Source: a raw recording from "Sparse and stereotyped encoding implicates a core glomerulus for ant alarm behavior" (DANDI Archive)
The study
The authors image odour-evoked calcium in the antennal lobe, the brain's first smell centre, of living clonal raider ants (Ooceraea biroi). They ask how alarm pheromones are represented across its glomeruli and how alike this is between individuals. Alarm pheromones, general odorants and a paraffin oil control were tested.

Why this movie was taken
It is one of many recordings, from the general odorant set; nobody chose it for what it shows. A transgenic worker (60 days adult; ObirOrco-QF2, 15xQUAS-GCaMP6s) received 48% isopropanol from 2.3 to 7.3 s. GCaMP6s in olfactory sensory neuron axons brightens as calcium rises. Right antennal lobe, two-photon; stated orientation is up lateral, right anterior, though the picture may be rotated or mirrored. Left: fluorescence, dim planes brightened. Right: largest rise over the first two volumes, black 0% or less to white +150%; falls are not shown. Maximum projection of 8 of 33 planes (35-140 µm deep, 15 µm apart), so depth is lost and activity between planes can be missed. 40 volumes, 0.83 per second (about 1.2 s apart), 0-47.18 s; 0.385 µm per pixel. Sideways shifts were corrected per plane; bleaching was not. Movement or depth drift can cause speckle, patches or bright edges on the right.

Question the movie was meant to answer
Does fluorescence in the antennal lobe change with isopropanol, and if so where, when and for how long?

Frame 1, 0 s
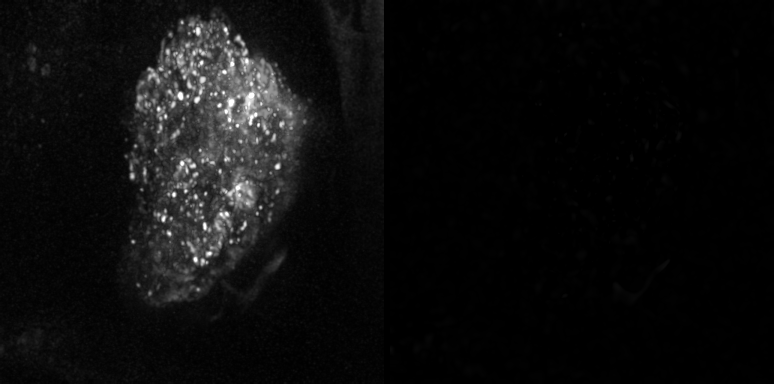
The ant's antennal lobe is at rest here, 2.3 s before isopropanol arrives. Olfactory sensory neurons in the antenna detect odorants with receptor channels built from a tuning receptor (OR) and the shared co-receptor Orco. In insects generally, neurons expressing the same OR send their axons to the same glomerulus, where they drive projection neurons and local interneurons. Clonal raider ants have about 500 glomeruli, so an odour's identity can be carried by which glomeruli become active. GCaMP6s is in the Orco neurons' axons, so a rise would report calcium entering their terminals as spikes arrive; the downstream neurons are unlabelled.

The axons fill a compact lobe with resting fluorescence, and a few rounded patches within it are probably individual glomeruli, though the projection stacks many on top of each other. The dense bright puncta may be axonal swellings or accumulated sensor; being bright at rest, they do not by themselves show activity. A faint process beside the lobe could be a nerve branch or a trachea.

The change map is almost empty, with no glomerulus standing out, but this volume is part of its own baseline, so that is expected. The test is whether isopropanol recruits a few glomeruli, many, or none, and for how long.

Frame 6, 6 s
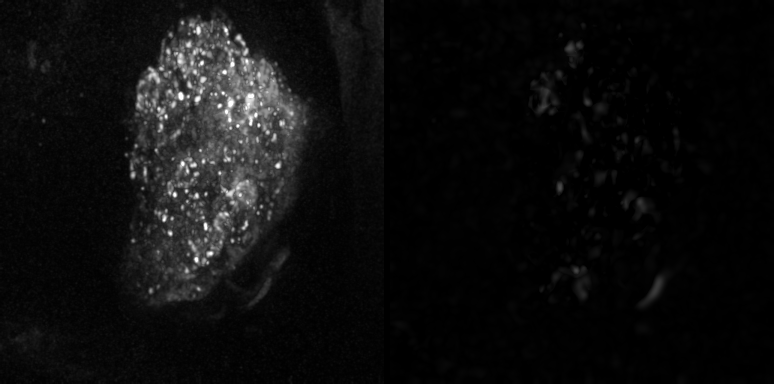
Some Orco neuron axons may now be starting to respond to isopropanol, but the evidence is still weak. By 6 s, 3.7 s into the odour, small patches of modest rise stand out at the lobe's narrow end, along the nearby margin, beside the bright rounded glomerulus and at the opposite end. The marginal and narrow-end patches first showed faintly at 5 s and then strengthened, as expected if spikes were bringing calcium into terminals of a few neuron types while GCaMP6s followed with its slow kinetics. Another patch in the middle of the lobe appeared at 5 s and largely faded by 6 s, so not every patch is a response.

Movement is a strong alternative. The process outside the lobe shifts and doubles its outline from about 2 s, and the rounded glomerulus changes shape, suggesting the brain is drifting through the imaging planes. The lobe shows no general rise. A real response should persist in the same glomeruli and decline after 7.3 s.

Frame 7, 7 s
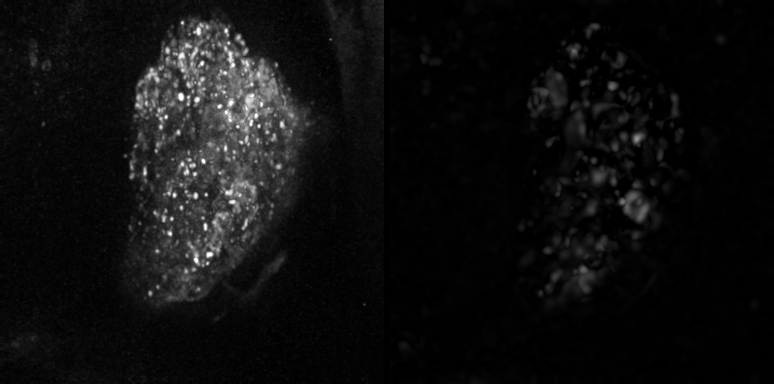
The lobe's sudden, scattered rise at 7 s probably comes mostly from tissue movement, though a few Orco neuron types may be responding underneath. Within one volume, rises spread from a handful of patches to small spots and crescents over much of the lobe, while the axons' overall fluorescence does not clearly increase. The process outside the lobe changes shape in the same interval, and its own apparent rise nearly vanishes. This fits the brain shifting in depth, carrying bright puncta and glomerular edges into different planes.

The best candidate response is the rounded glomerulus, where the rise grows from a partial patch into a ring; the margin and narrow-end patches also persist. In other Hymenoptera, sensory axons often end in a glomerulus's outer layer, so calcium entry could produce a ring, but so could a displaced edge. The glomerulus is not obviously brighter in raw fluorescence, which leaves the response unproven just before odour offset.

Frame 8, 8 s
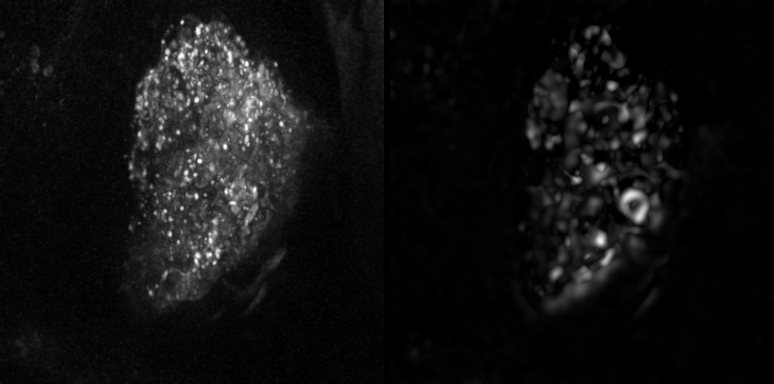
The ant's brain has probably moved again, more strongly, and that movement accounts for much of this jump about 1 s after isopropanol ended. The apparent rise strengthens almost everywhere in the lobe, but the axons' bright puncta look rearranged and often dimmer rather than generally brighter. The process outside the lobe splits into two strands and gains its own rise, while a continuous band of increase spills along the adjacent lobe margin. Calcium entry into a few glomeruli would not move that process or trace the lobe's edge.

The rounded glomerulus remains the best candidate: its ring has stayed in place since 7 s and is now much stronger. GCaMP6s lags spiking, so a peak just after odour offset is plausible. However, its raw fluorescence looks distorted into streaks rather than evenly brighter, and a hollow ring is also what a shifted or smeared glomerulus would leave. A calcium response should outlast the movement and then decay smoothly; displacement should reverse when the tissue returns.

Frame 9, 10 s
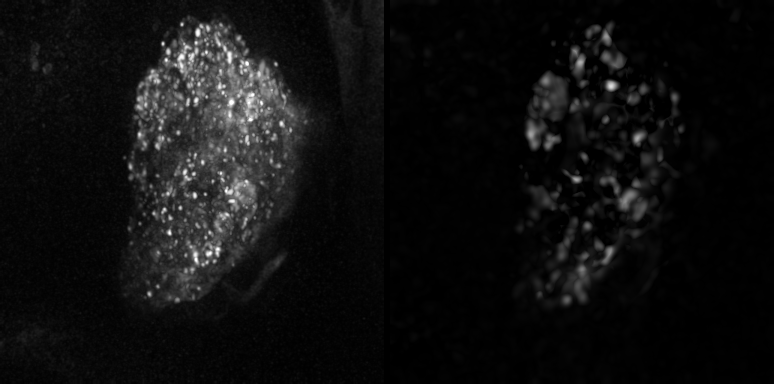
The ant's brain seems to have moved partly back, but most of the apparent rise stays: averaged over the lobe it falls by only about 30% within one volume. The loss is greatest near the outside process. The rounded glomerulus regains its round outline in raw fluorescence while its strong ring breaks into two patches of about half the strength. The process returns towards a single strand, and the smooth band along the adjacent margin largely disappears. Calcium clearing from the terminals should dim the glomerulus without restoring its shape, so the ring, which I called the best candidate, now looks mostly like a movement artefact.

A better candidate is the group of patches on the opposite margin, towards the narrow end. They keep their shape and strengthen slightly as the ring collapses, and the axons at the smaller ones look brighter. Orco neurons of a few types may still hold raised calcium 2–3 s after isopropanol. However, the lobe remains far from its resting appearance, so a lasting depth shift could explain both these patches and the many other rises that persist.

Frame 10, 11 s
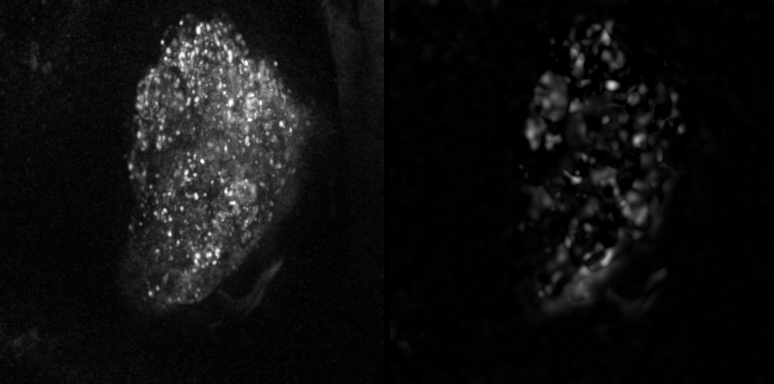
The ant's brain has probably shifted again, mainly in the part of the lobe nearest the outside process, so the new rise there is better explained by movement than by calcium. The process spreads back into a forked, doubled outline and gains its own rise, while a smooth band returns along the adjacent margin and around that end of the lobe, much as at 8 s but weaker. A late burst of Orco neuron activity nearly 4 s after isopropanol ended would not alter that process. Muscle contraction or gut pumping could move the brain this way, though neither is visible.

The patches on the opposite margin barely change in shape or strength through this second shift. That makes them less likely to be a product of these brief movements and keeps a lingering calcium rise in a few neuron types possible. However, they show no clear decay either, so a lasting depth offset since baseline remains just as plausible.

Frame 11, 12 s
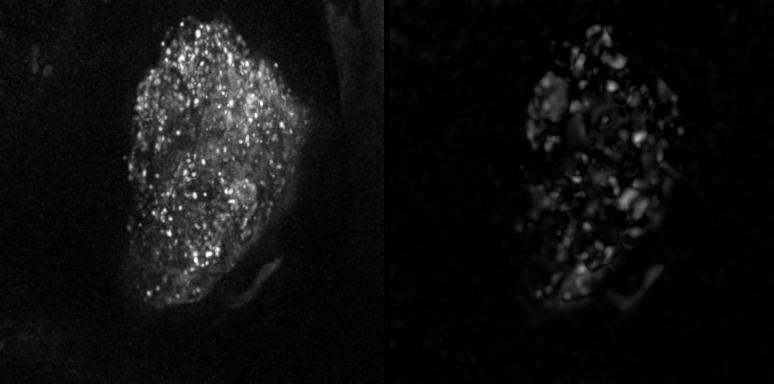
The ant's brain seems to have partly recoiled again, without settling back to where it was at baseline. The outside process gathers from a fork into one smooth strand and the band along the adjacent lobe margin shrinks, undoing much of the 11 s change within about one volume. The process still keeps its own apparent rise, however. That favours a lasting displacement that could hold false rises inside the lobe too.

The opposite-margin patches now behave differently from one another. The broad one nearer the narrow end holds its shape and strength, while the smaller one beside it dims. About 5 s after isopropanol ended, this could be calcium clearing from one set of Orco axons before another, but a single step during movement is not yet a decay. The rounded glomerulus still carries two separate patches rather than an even rise, and one strengthens as the tissue moves, which again suggests displacement. No glomerulus shows a clear isopropanol response.

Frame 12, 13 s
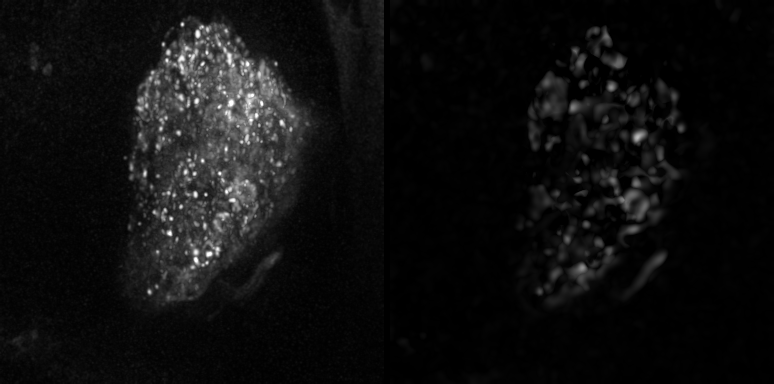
The tissue beside the ant's antennal lobe is still moving about 6 s after isopropanol ended, and this keeps reshaping the apparent rises inside the lobe. The outside process gains a stronger, straight band of rise, while in raw fluorescence it still has a faint bend and shows two close strands. In the same volume, the two patches in the rounded glomerulus join into a ring, with its brightest part weaker than before. With the odour gone, fresh calcium entry into that glomerulus's Orco axons is unlikely. A ring that breaks up and re-forms alongside movement of the process is better explained by the glomerulus's edge shifting relative to its baseline position.

The broad patch on the opposite margin keeps its shape but has weakened by about a third since 11 s, more than it had varied before, and its smaller neighbours have lost half or more. Slow calcium clearance could do this, 4-6 s after the odour, and so could tissue creeping back. Raw fluorescence cannot settle it, because the broad patch's axons are already slightly dimmer than at rest while the change map still shows a rise. The lobe shows no general rise, and an isopropanol response remains unproven.

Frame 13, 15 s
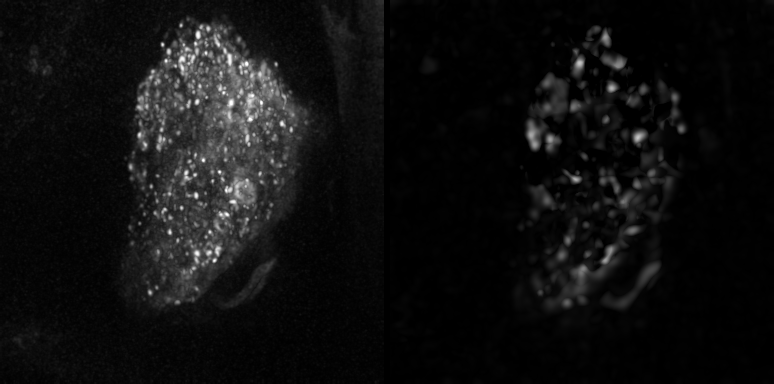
The rounded glomerulus now gives its clearest sign of no lasting isopropanol response. Its Orco axons regain a crisp, round outline in raw fluorescence, yet its ring of apparent rise is almost gone one volume later. Calcium clearance alone would dim the glomerulus without restoring its shape, so the ring at 13 s was mostly displacement.

The tissue has not settled everywhere. The outside process regains its bent end and a doubled outline, and a smooth band broadens along the facing lobe margin, as in earlier shifts. The ant's brain is probably deforming or tilting rather than moving as one block.

On the opposite margin, the broad patch changes little, but its smaller neighbours brighten about 7 s after odour offset. That weakens my suggestion that they were slowly clearing odour-evoked calcium. Late or spontaneous spiking in those axons is possible, but a rise during renewed movement more probably reflects puncta shifting into new positions.

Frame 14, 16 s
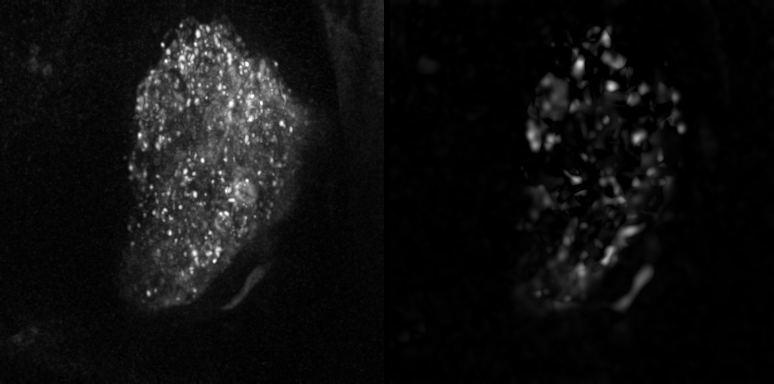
The ant's brain has partly recoiled again near the outside process, and that accounts for most of this change. The process contracts from a bent, doubled outline into one smooth strand, while the broad band on the facing lobe margin shrinks within one volume, as at 12 s. Two elongated patches just inside that margin persist, and one lengthens. Those axons could hold raised calcium, but a change so closely tied to the process is more probably displaced tissue.

The rounded glomerulus keeps its round outline in raw fluorescence while the faint rise over it weakens further, so its terminals are not filling with calcium. A hook of rise beside it partly closes, again suggesting shifting edges.

On the opposite margin, the broad patch and its neighbours barely change. GCaMP6s usually decays within a few seconds of brief activity, so stable patches more than 8 s after isopropanol need continued firing or a lasting offset. The offset is more likely, because the outside process still carries its own rise and the lobe as a whole has not returned to its resting appearance.

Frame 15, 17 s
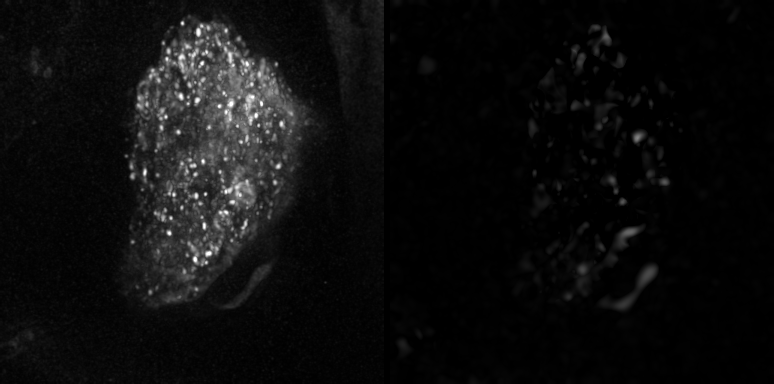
The ant's antennal lobe loses most of its apparent rise within one volume, nearly 10 s after isopropanol ended, probably because the brain has shifted again rather than because calcium has cleared. The axons return closer to their resting arrangement in the same step. The broad patch on the opposite margin, present since 6 s, falls to a faint trace together with its smaller neighbours, while the hook by the rounded glomerulus breaks into small spots. Calcium in Orco axons should clear gradually after spiking stops, not hold for seconds and then collapse at once in many places. The broad patch, my better candidate at 10 s, now looks mostly like a lasting displacement.

The return is incomplete: the outside process bends again and keeps its rise, as does the patch on the facing margin. Puncta that moved out of a plane would also leave black, since falls are hidden. One compact spot inside the lobe also persists. It is a better candidate by timing, because it jumped from under 10% to about 50% in the last odour volume and raw fluorescence rose there too. But it appeared with the lobe-wide displacement and loses about a third of its rise now, so a punctum brought into a plane explains it as well as calcium does.

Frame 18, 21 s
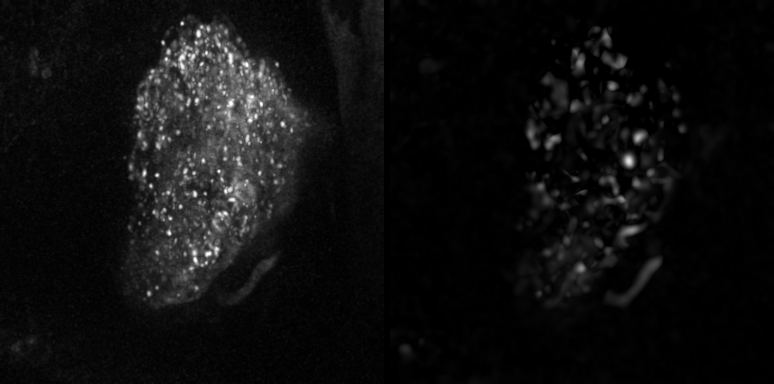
The ant's brain has probably shifted again by 21 s, but one small site inside the lobe follows a different course. A compact spot appears there at 18 s beside the one that persisted at 17 s, then strengthens over the next two volumes, including 19 s, when most of the lobe is quiet. Raw fluorescence brightens at the same place, by roughly 30% at 18 s and more than 80% at 21 s. Calcium could therefore be building up in a small group of Orco axon terminals, but the spot starts more than 10 s after isopropanol ended, so it would be spontaneous firing rather than an odour response. Bright puncta drifting into a plane would raise raw fluorescence in the same way.

The rest changes abruptly between 19 and 21 s: scattered rises return across the lobe while many raw puncta look dimmer. The opposite-margin patches reappear together without odour, supporting displacement. The outside process barely changes this time, but a faint rise beyond the lobe's edge also points to moving tissue.

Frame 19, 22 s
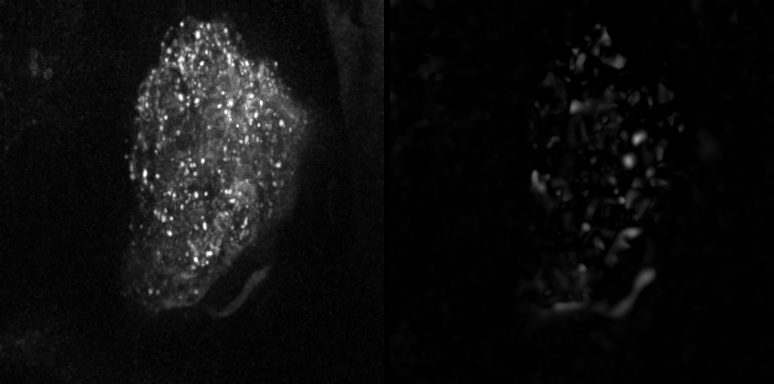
The ant's brain has probably shifted again, nearly 15 s after isopropanol ended, and most of the scattered rises at 21 s have gone within one volume. On the opposite margin, the patches nearer the narrow end collapse together, while a different patch strengthens farther along. Orco axons clearing calcium would dim in place. This exchange of sites fits displaced tissue better, as does the outside process, which slides, narrows and bends as a thin band of rise appears along the nearby end of the lobe.

The paired compact spots stay in place through this shift. The brighter one dims clearly, while its neighbour changes much less. Calcium clearing from a small group of terminals after spontaneous firing could look like this, but so could a punctum slipping partly out of its plane. Neither fits a response to isopropanol, given how late the brighter spot built up. The elongated patch inside the facing margin also persists, but its position near the moving process keeps it doubtful.

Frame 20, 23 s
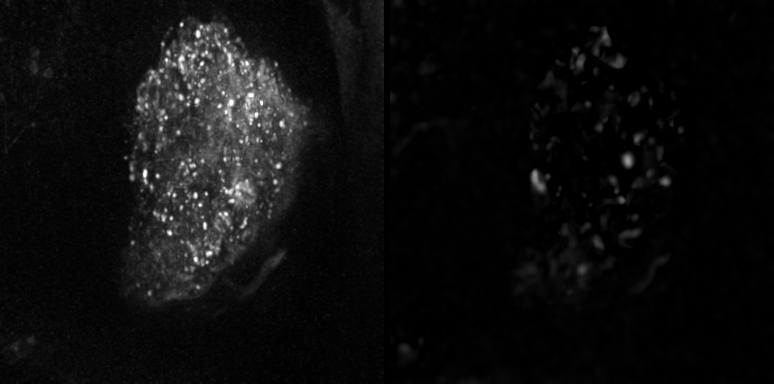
The ant's brain has probably moved again, about 16 s after isopropanol ended, and parts of it now lie closer to their baseline position. The rounded glomerulus recovers a crisp outline in raw fluorescence with almost no rise over it, so its Orco axons show no sustained response. The outside process keeps its shape in the change map but loses much of its apparent rise, and the band along the nearby end of the lobe vanishes. The return is uneven: a diffuse, faint rise spreads inside that end, and faint structures outside the lobe also show rises, which odour-evoked calcium in Orco axons would not explain.

The paired compact spots now diverge, one fading further while the other holds or strengthens slightly. The patch farther along the opposite margin strengthens for a second volume. Spontaneous firing in a few axons could do this, but bright puncta settling into new positions is more likely. Neither site follows the odour's timing.

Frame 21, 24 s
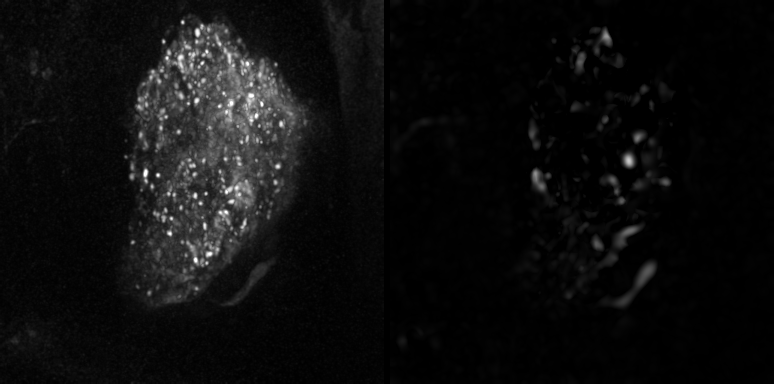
Tissue beside the ant's antennal lobe has shifted again, about 17 s after isopropanol ended, while the lobe as a whole stays much as it was at 23 s. The outside process bends into a smooth strand and its apparent rise strengthens sharply. Just inside the facing lobe margin, the elongated patch lengthens and brightens in the same volume. The diffuse rise I described in the nearby end of the lobe largely fades, so it too was probably passing displacement. The rounded glomerulus keeps its granular, round form with only a slight rise, so calcium is not filling its Orco axons.

The paired compact spots keep their positions through this shift, and the stronger one brightens a little further, with a matching gain in raw fluorescence. Spontaneous firing in a few terminals remains possible, but a punctum shifted into a plane would brighten in raw fluorescence too. The strong patch on the opposite margin stays in place at about the same strength, while another appears along that edge. None of this follows the odour's timing.

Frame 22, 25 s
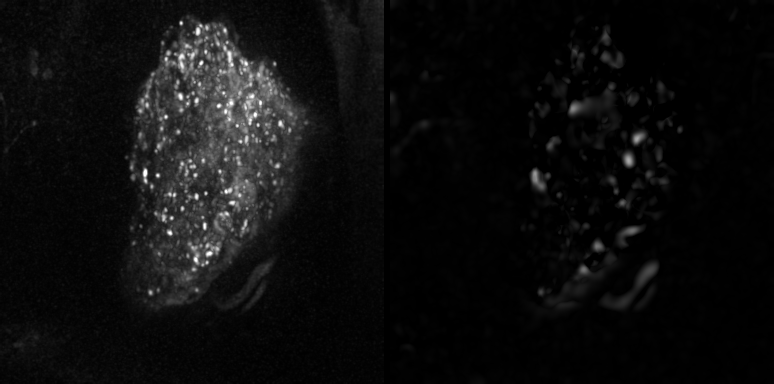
The ant's brain has probably shifted again, about 18 s after isopropanol ended, with the strongest deformation beside the outside process. That process splits from one bent strand into two, and the smooth band of rise returns along the facing lobe margin, the same pairing seen at 8, 11 and 15 s. The repetition suggests the tissue is moving back and forth between similar positions, perhaps driven by muscle or gut contractions that are not visible here.

A broad, diffuse patch with one bright edge also appears midway toward the narrow end. Spontaneous firing in one group of Orco axons could cause it, but raw fluorescence there stays dim and the patch arises during the shift, so displacement is more likely.

The paired compact spots and the strong opposite-margin patch stay in place. The spots become more equal as one dims slightly and the other brightens. Their persistence alone cannot separate continued firing from a lasting offset, and neither gives a response timed to isopropanol.

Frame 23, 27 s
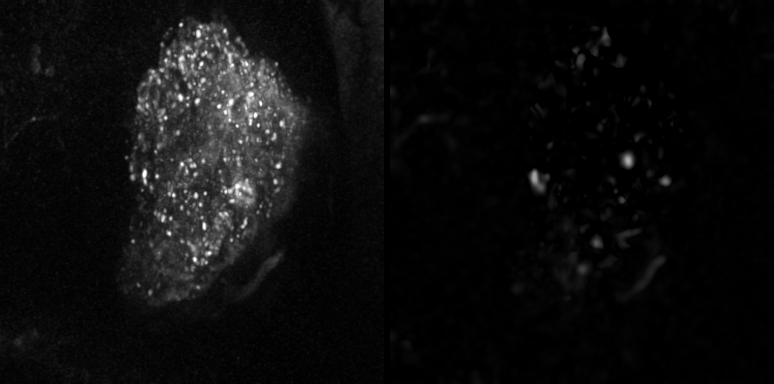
The ant's brain has probably swung back toward its baseline position, nearly 20 s after isopropanol ended, repeating the partial return at 23 s. The rounded glomerulus regains its crisp outline in raw fluorescence with almost no rise over it, which again argues against sustained calcium in its Orco axons. The outside process gathers from two strands into one and loses much of its rise, while the band on the facing margin disappears and a faint, diffuse rise returns inside that end of the lobe. The broad patch that appeared midway at 25 s vanishes too, so it was probably displaced tissue rather than spontaneous firing.

The paired compact spots now separate: one collapses to a faint streak within a volume, faster than GCaMP6s would usually clear, while the other stays strong. That survivor and the opposite-margin patch have held through both tissue positions, so this back-and-forth alone does not explain them. Continued spontaneous firing or a lasting local offset could, but neither follows the odour's timing.

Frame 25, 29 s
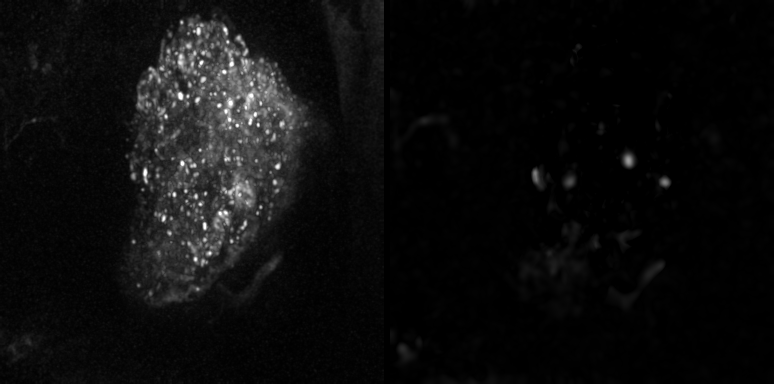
The ant's antennal lobe comes closest to its resting position at 28 s and largely stays there at 29 s, more than 21 s after isopropanol ended. The outside process loses nearly all its apparent rise at 28 s along with most scattered patches in the lobe. One volume later its rise is back, together with a diffuse rise in the nearby end of the lobe, but the rest of the lobe hardly changes, so this movement is local.

Three compact sites hold through both steps: the surviving paired spot, the opposite-margin patch and a spot between the rounded glomerulus and the facing margin, which has grown gradually since the seconds after the odour. Raw fluorescence is about 60-90% above rest at all three. Because they remain when the lobe and process show almost no offset, my whole-tissue explanation for them weakens. Ongoing spontaneous firing in small groups of Orco axons gains some ground, although puncta displaced locally would brighten in the same way. A fourth spot appears beside the opposite-margin patch at 29 s without any raw gain, so it is more doubtful. None of these sites shows a response timed to isopropanol.

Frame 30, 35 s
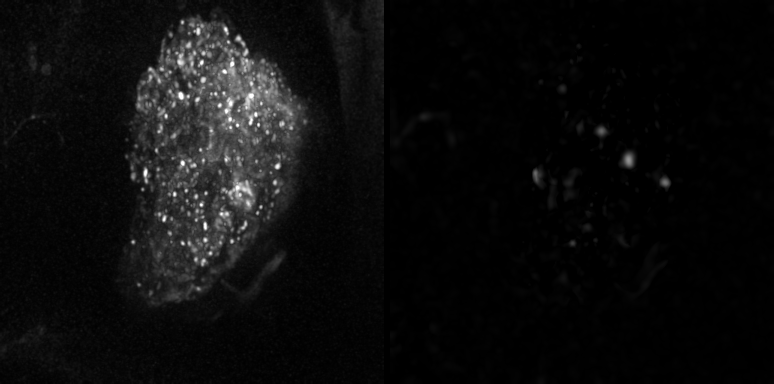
The ant's antennal lobe has nearly settled, 22-28 s after isopropanol ended, while the process outside it keeps moving. The process's rise weakens at 30 s, strengthens at 31, weakens at 33, peaks as a doubled outline at 34 and nearly vanishes at 35. The axons in the lobe keep almost the same arrangement throughout. The process may therefore be a trachea or nerve branch pulled on its own, perhaps by repeated muscle or gut contractions, though volumes 1.2 s apart could miss faster movement.

The surviving paired spot and the spot beside the rounded glomerulus barely change, and the opposite-margin patch weakens only slightly. Movement of the process does not explain them, but such steadiness also tempers my support for spontaneous firing at 29 s: irregular bursts should make GCaMP6s fluctuate. Steady firing or puncta locally displaced since baseline would fit better, and the margin patch's crescent shape suggests a shifted edge.

The doubtful fourth spot breaks into a faint smear, while another, toward the narrow end, appears at 30 s and persists. The rounded glomerulus stays crisp without a filled rise, so nothing here indicates a lasting isopropanol response.

